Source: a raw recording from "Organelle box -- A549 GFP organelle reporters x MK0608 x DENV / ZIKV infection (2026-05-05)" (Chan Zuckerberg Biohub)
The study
Live A549 human lung adenocarcinoma cells carrying one GFP organelle marker and one mCherry virus reporter were imaged every 6 h, with or without dengue or Zika infection, and with the viral replication inhibitor MK-0608 or its solvent DMSO.

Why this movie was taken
It is one of 16 fields from well F2, the uninfected DMSO control; companion wells with this marker are uninfected with 30 µM MK-0608 (F3) and Zika-infected with DMSO (F4). Top left: GFP-TOMM20 (mitochondrial outer membrane), maximum projection that may not span the full cell depth. Top right: label-free phase, one plane. Bottom left: mCherry pAL17, a Zika translocation sensor; from general knowledge, such sensors are anchored in the endoplasmic reticulum and enter the nucleus when cut by the viral protease. Bottom right: merge, GFP green, mCherry magenta. Spinning-disk confocal, 0.353 µm per pixel, fixed contrast, gamma 0.7; bright parts can saturate. Four frames at 0, 6, 12 and 18 h after the first frame; cells can move, divide or detach unseen between them. No bleaching, drift or focus correction was added. Fields may overlap and are not independent replicates. It was not chosen for any event.

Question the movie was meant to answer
Without virus or antiviral, how do the mitochondria, the sensor's distribution and the cells look over 18 h, and does anything change?

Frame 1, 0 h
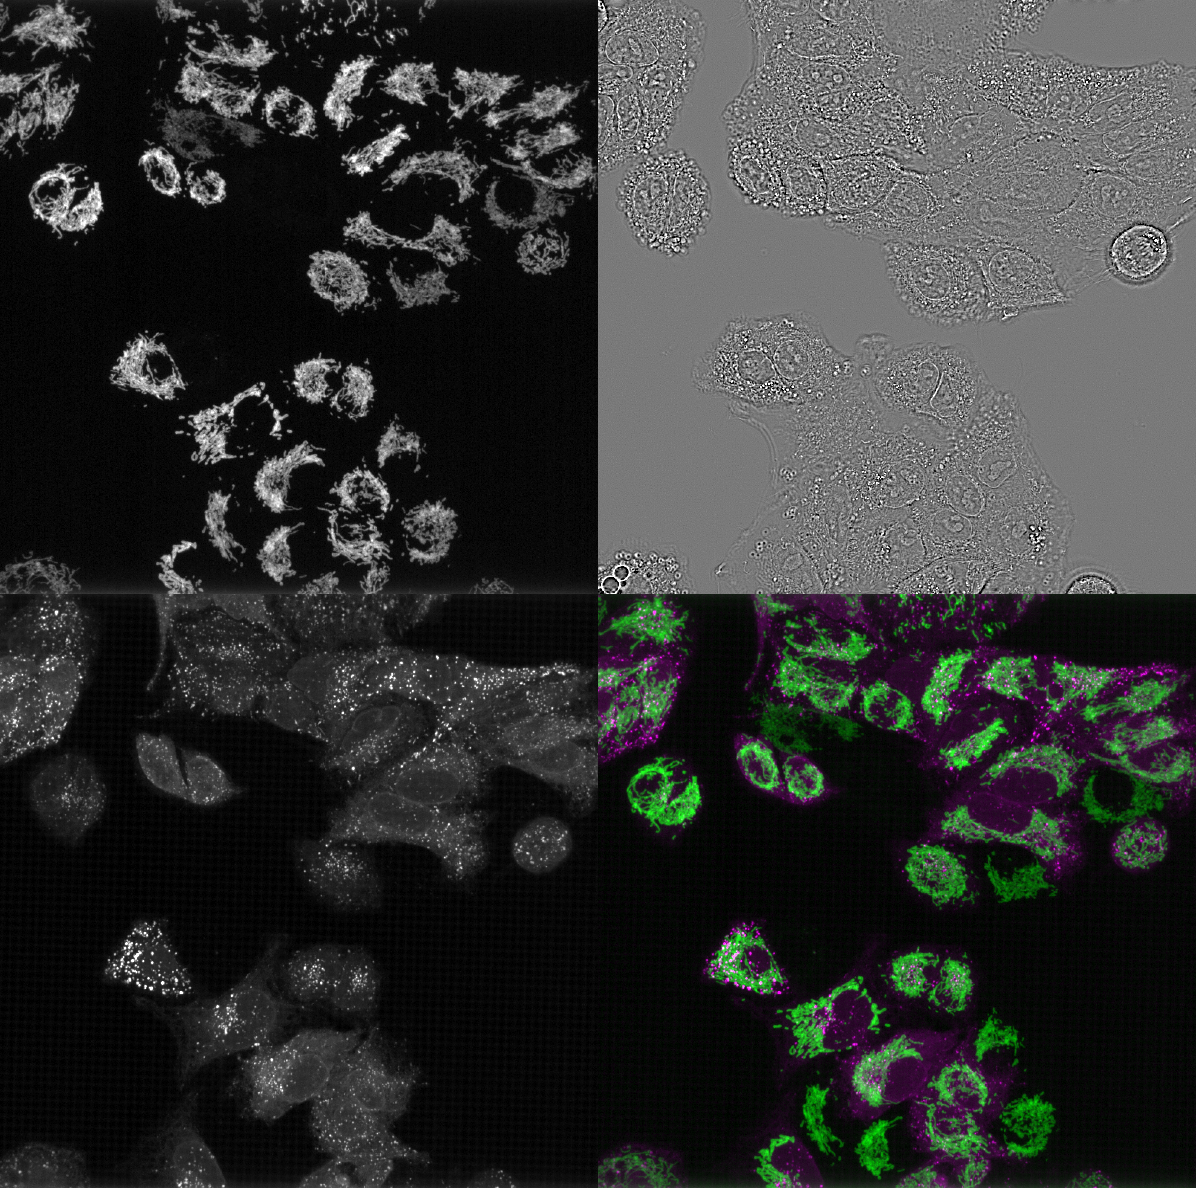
These are A549 lung epithelial cancer cells growing as cohesive islands with open substrate between them. GFP-TOMM20, part of the mitochondrial import machinery, outlines a network that normally remodels by fusion and fission and moves along microtubules. The sensor reports viral protease: it should stay tethered to the ER until NS2B-NS3 cuts it and the mCherry enters the nucleus. Flaviviruses replicate on ER membranes and can alter mitochondria, while MK-0608 blocks viral RNA synthesis. With neither virus nor drug here, the field sets the baseline for growth, mitochondrial shape and sensor background.

The spread cells look viable and cover about two thirds of the substrate, with mitochondria forming dense tubular networks around nuclei or crescents to one side. TOMM20 brightness varies, probably through unequal expression. The sensor is also uneven: most expressing cells carry a diffuse haze with bright puncta, possibly mCherry accumulating in lysosomes or aggregates, and several nuclei are outlined by a thin sensor rim, as expected for ER continuous with the nuclear envelope. Faint haze inside nuclei is, without virus, background rather than protease activity. Some cells lack the sensor, and two neighbours in the upper island lack TOMM20 signal too, so darkness in fluorescence does not mean open substrate. One round, phase-bright cell at the upper island's edge has mitochondria throughout its body and thin fibres reaching the substrate, probably mitotic, though detachment is possible; another round cell is cut by the lower border. Two closely apposed pairs with compact mitochondria, one per island, may be recent daughters.

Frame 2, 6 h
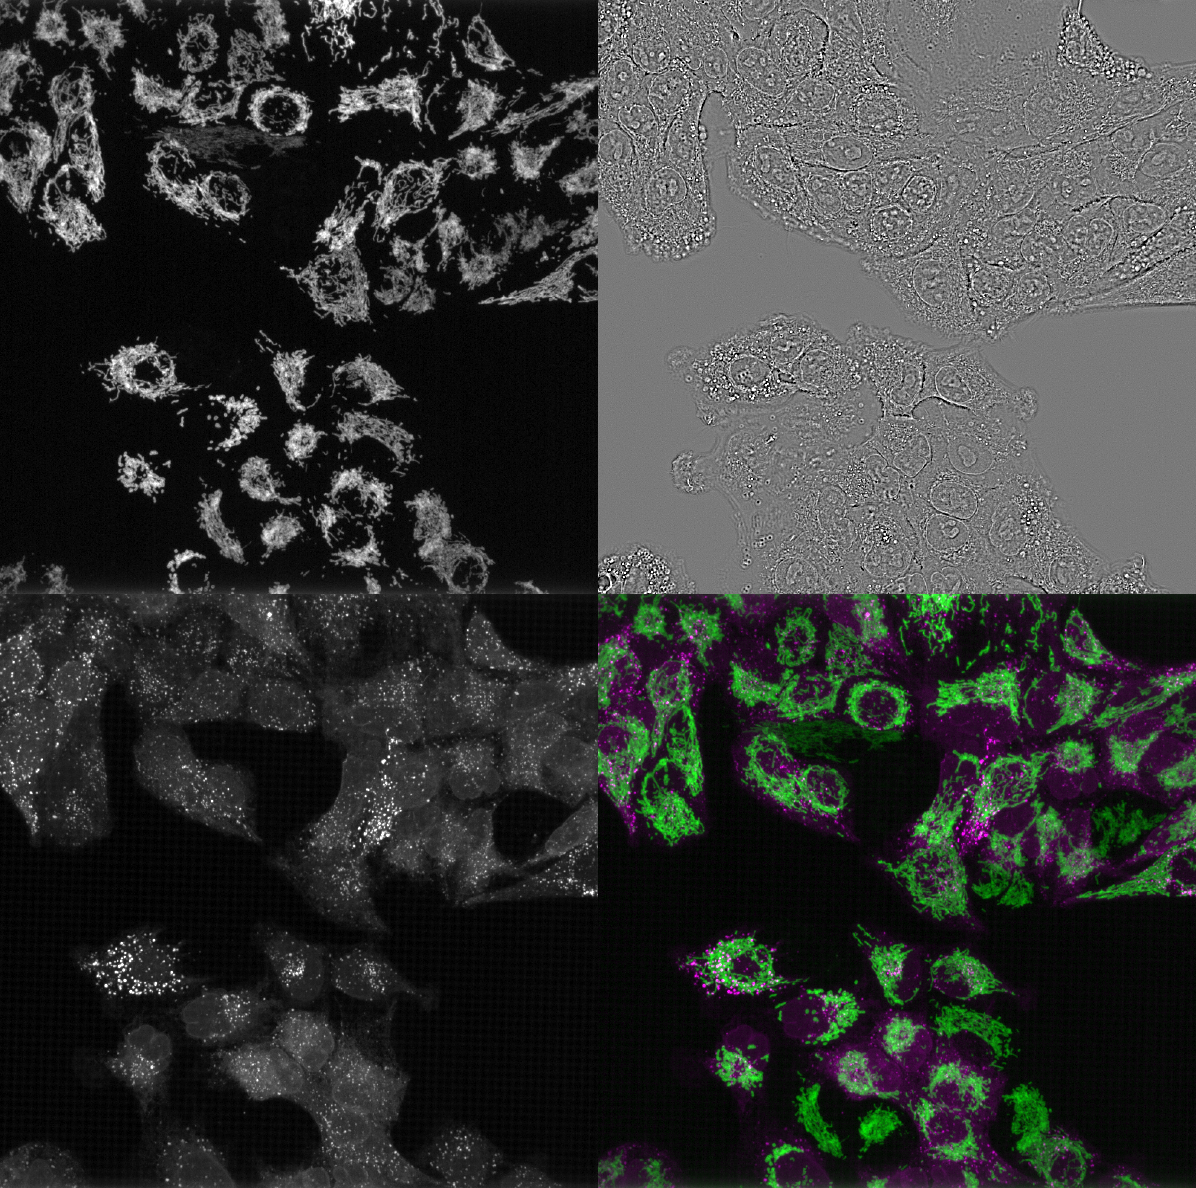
The cells are spreading into open substrate and dividing. Cell cover rises from about 65% to 72%; the left-hand cells have flattened and merged into a sheet, and the upper and lower islands now almost meet. Unequal reporter expression lets some cells be followed as families across the gap. The two unlabelled cells of the upper island have become four with smaller nuclei, in a patch enclosed by labelled neighbours. Two dim-TOMM20, sensor-negative cells in that island have each become two equally dim ones. At the lower island's left margin, a single cell with a very large nucleus and short, thick mitochondria is now two smaller cells with the same mitochondria and lobed nuclei. Division is the likely cause in each case, although no cleavage was caught; the lobes may be nuclei still reshaping after mitosis or missegregated chromosomes. Both round cells are gone and spread cells occupy their places, which fits mitotic exit. The compact pairs have flattened, and the lower pair has moved apart.

TOMM20 otherwise marks mostly elongated networks. They run parallel in a stretched cell along the island's edge, probably following its microtubules. Sensor puncta stay bright in one lower cell and are now densely clustered in one cell of the upper island. Sensor still rims nuclei, and diffuse nuclear haze shows no clear field-wide rise, so it is best read as protease-independent background.

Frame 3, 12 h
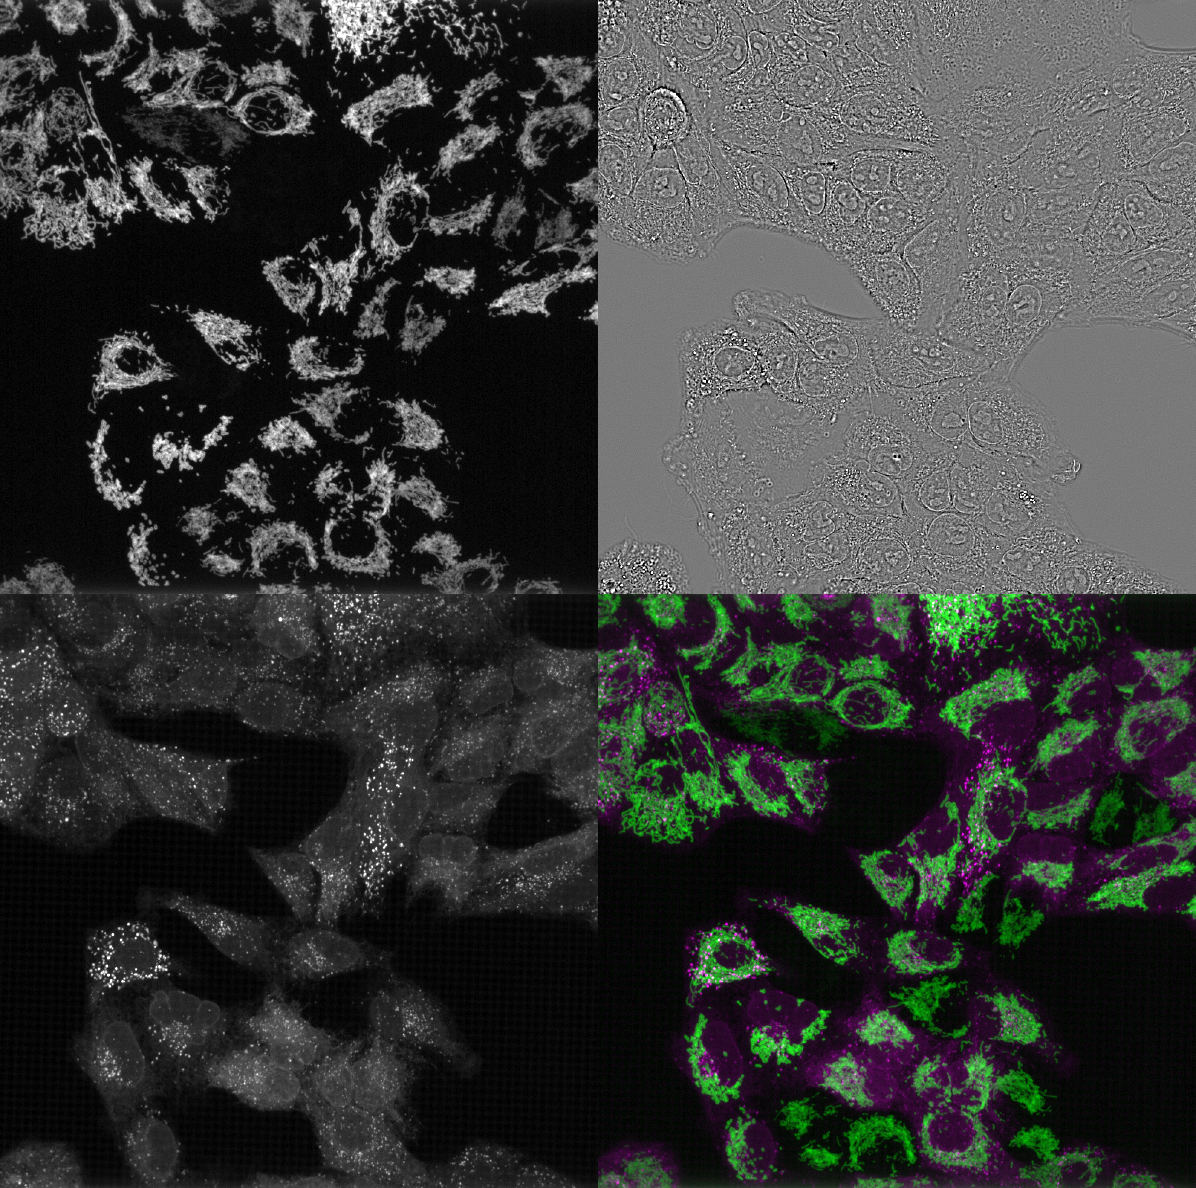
The uninfected cells keep closing open substrate, with cover rising from about 72% to 78%, which suggests the culture is still healthy. The cleft between the upper-left cells and the central island has sealed, and the upper and lower islands now join across a bridge of cells, probably through lamellipodial spreading and migration, with new cells adding area. The unlabelled family in the upper island still has four nuclei. A cell in the upper-left sheet has rounded into a phase-bright ring with mitochondria and sensor puncta across its body, which fits entry into mitosis, though its chromosomes are unmarked.

Mitochondrial shape still differs between families of cells. Most TOMM20 networks remain tubular, but the two probable sisters at the lower island's left margin still hold the short, thick pieces seen in their presumed parent, now gathered in crescents beside the nucleus. One sister's nucleus is now a smooth oval, while the other's remains lobed. Without virus or drug, this points to a fission, fusion or stress state passed through division; reporter overexpression may contribute.

Sensor puncta persist in the same lower-left cell. Those clustered in the upper-island cell at 6 h now string out along its length in similar number, so they have dispersed. They are probably lysosomal or aggregated mCherry. Some nuclei stay hazy without a field-wide rise, so the background reading holds.

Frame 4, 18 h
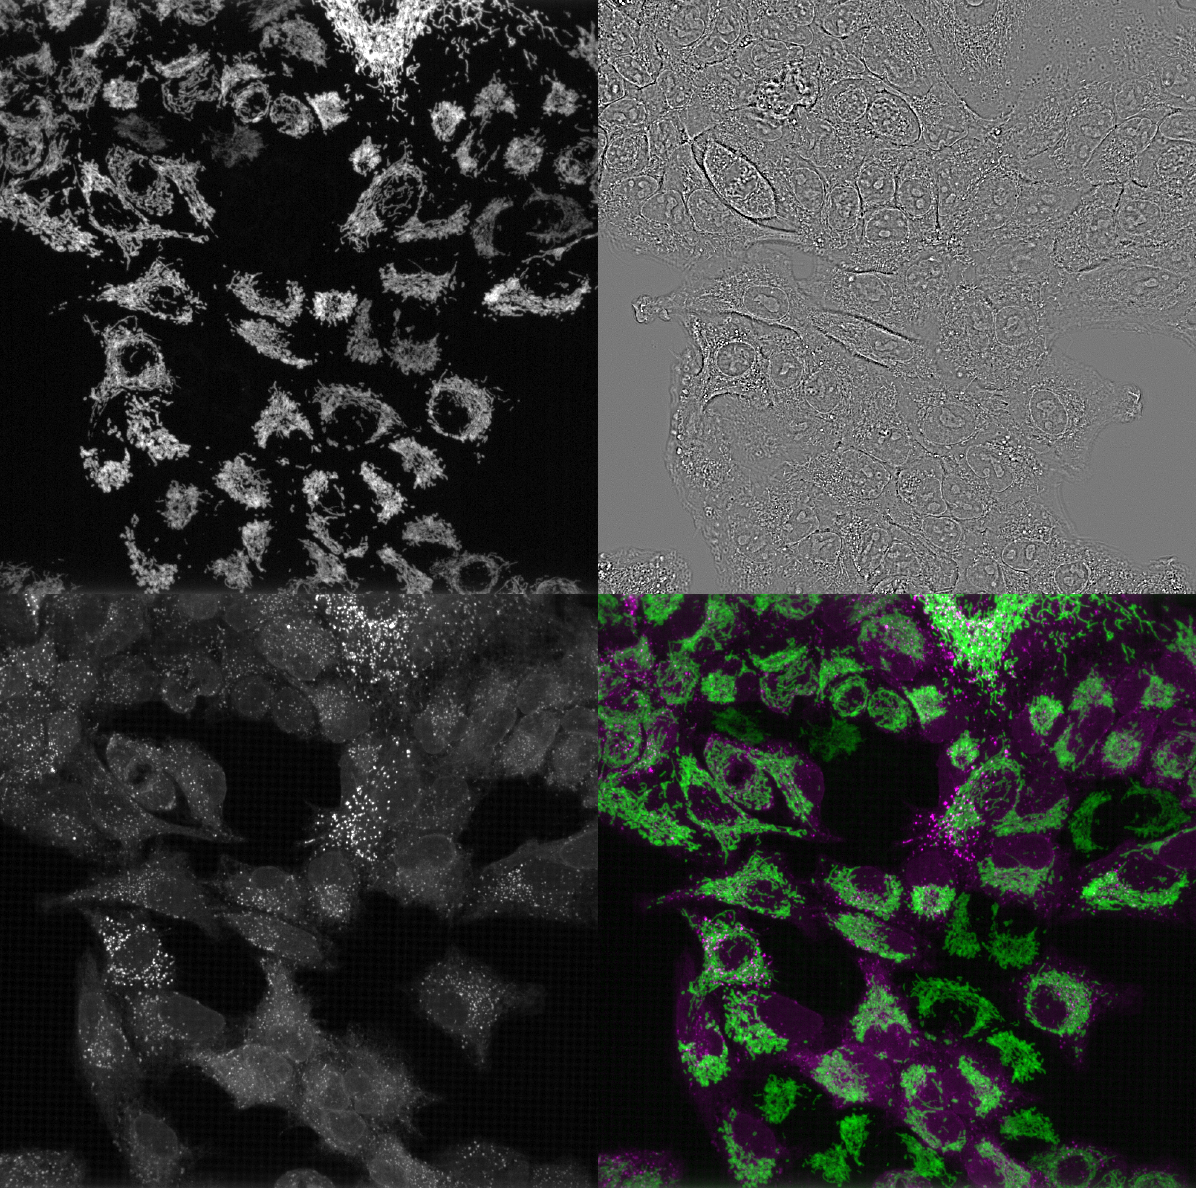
The uninfected culture keeps growing and now covers about 85% of the substrate. The left-hand inlet between the upper sheet and lower island has largely closed behind a stretched cell with a ruffled tip, while another protrudes into the shrinking right-hand gap. Division probably continues in the upper island: a single cell with a large mitochondrial ring has been replaced by two adjoining cells with smaller rings, and the one very dim TOMM20 cell by two equally dim ones. The rounded cell in the upper-left sheet is gone. Nearby, a spindle-shaped cell has pulled in behind a phase-bright edge, with sensor and mitochondria excluded from its core; it may be entering mitosis or hold a vacuole. A lumpy, phase-rough, two-lobed body in the same island keeps tubular mitochondria, so a blebbing or dividing cell is as plausible as a dying one.

At the lower-left margin, the short, thick TOMM20 pieces are packed into denser masses with fewer scattered ones, which may reflect more fusion or simply tighter positioning. Both nuclei there are now smooth ovals. Elsewhere networks stay mostly tubular.

Puncta that lined the central cell now gather to one side of its nucleus, about as many as before. Having been clustered at 6 h and spread at 12 h, they have moved both ways, as lysosomes can on microtubules (PMC9452499). The lower-left cell keeps its puncta, but fewer are very bright. Nuclear haze shows no field-wide rise: over 18 h the baseline is growth, division and cell-to-cell variation, without a protease-like sensor response.

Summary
GFP-TOMM20 marks mitochondria, whose shape and position depend on fusion, fission and microtubule transport. The mCherry sensor should stay tethered to the ER unless a viral protease releases it to the nucleus. At 0 h the A549 cells formed separate islands covering about 65% of the substrate, with mostly tubular mitochondria around or beside nuclei and two round, probably mitotic cells. By 6 h the islands had spread to about 72%, both round cells had gone, and several families had grown: two unlabelled cells became four, two dim-TOMM20 cells became two each, and a large lower-left cell probably gave two with lobed nuclei. By 12 h the islands had joined (about 78%) and another cell had rounded. By 18 h (about 85%) that cell was gone, a ring-shaped mitochondrial network and a very dim cell had each been replaced by two, and much of the inlet and right-hand gap had closed. Division is the best explanation, although no cleavage was caught. The lower-left family kept short, thick mitochondria from 0 h, packed more densely at 18 h. Sensor puncta and nuclear haze varied between cells throughout.

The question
Largely answered for this field. Without virus or drug, the cells stay mostly spread, probably divide, and cover more substrate in every interval. Mitochondria remain largely tubular; the lower-left family is a local exception present from the start, without field-wide fragmentation. The sensor keeps a haze with puncta, rims many nuclei as ER-continuous membrane would, and shows no obvious field-wide shift into nuclei. In two companion Zika fields, by contrast, many nuclei outshine their cytoplasm by 18 h, so the sensor can report such a shift. A single faintly hazy nucleus would still be weak evidence of infection. Lacking nuclear and ER markers, the movie gives only a rough nuclear fraction. Six-hour gaps hide cleavages and losses, there is no untreated control for DMSO, and one field is not a replicate.

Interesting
1. Sensor puncta stay concentrated in particular cells. In one upper-island cell they seem clustered at 6 h, strung out at 12 h and clustered again at 18 h, in similar number, so their positioning looks reversible. In a lower-left cell they persist for 18 h, but very bright ones become fewer while the field's puncta do not fade. Lysosomal mCherry is plausible, since mCherry stays fluorescent in lysosomes (PMC3931630). Persistence is fairly certain, identity is not. LAMP1 labelling, frequent imaging and nocodazole would test it.

2. A broad, flat region at the top holds sparse, long mitochondrial tubules from 0 h. A dense mitochondrial mass moves into view by 12 h and grows by 18 h, together with bright sensor puncta. It may be one giant polyploid or senescent-like cell shifting into the field, though overlapping cells are possible. Confidence is low; DNA and membrane stains, ploidy and β-galactosidase would help.

3. Reporter expression divides the cells into classes: some TOMM20-positive cells show almost no sensor, and a patch of the upper island lacks both reporters. Probable daughters share their parent's level, so expression looks heritable over a division; its cause, silencing or a mixed population, is unknown. Sensor-negative cells could hide infection, and doubly dark ones could be mistaken for gaps. Sorting, clonal tracking and viral-antigen staining in the Zika well would test this.

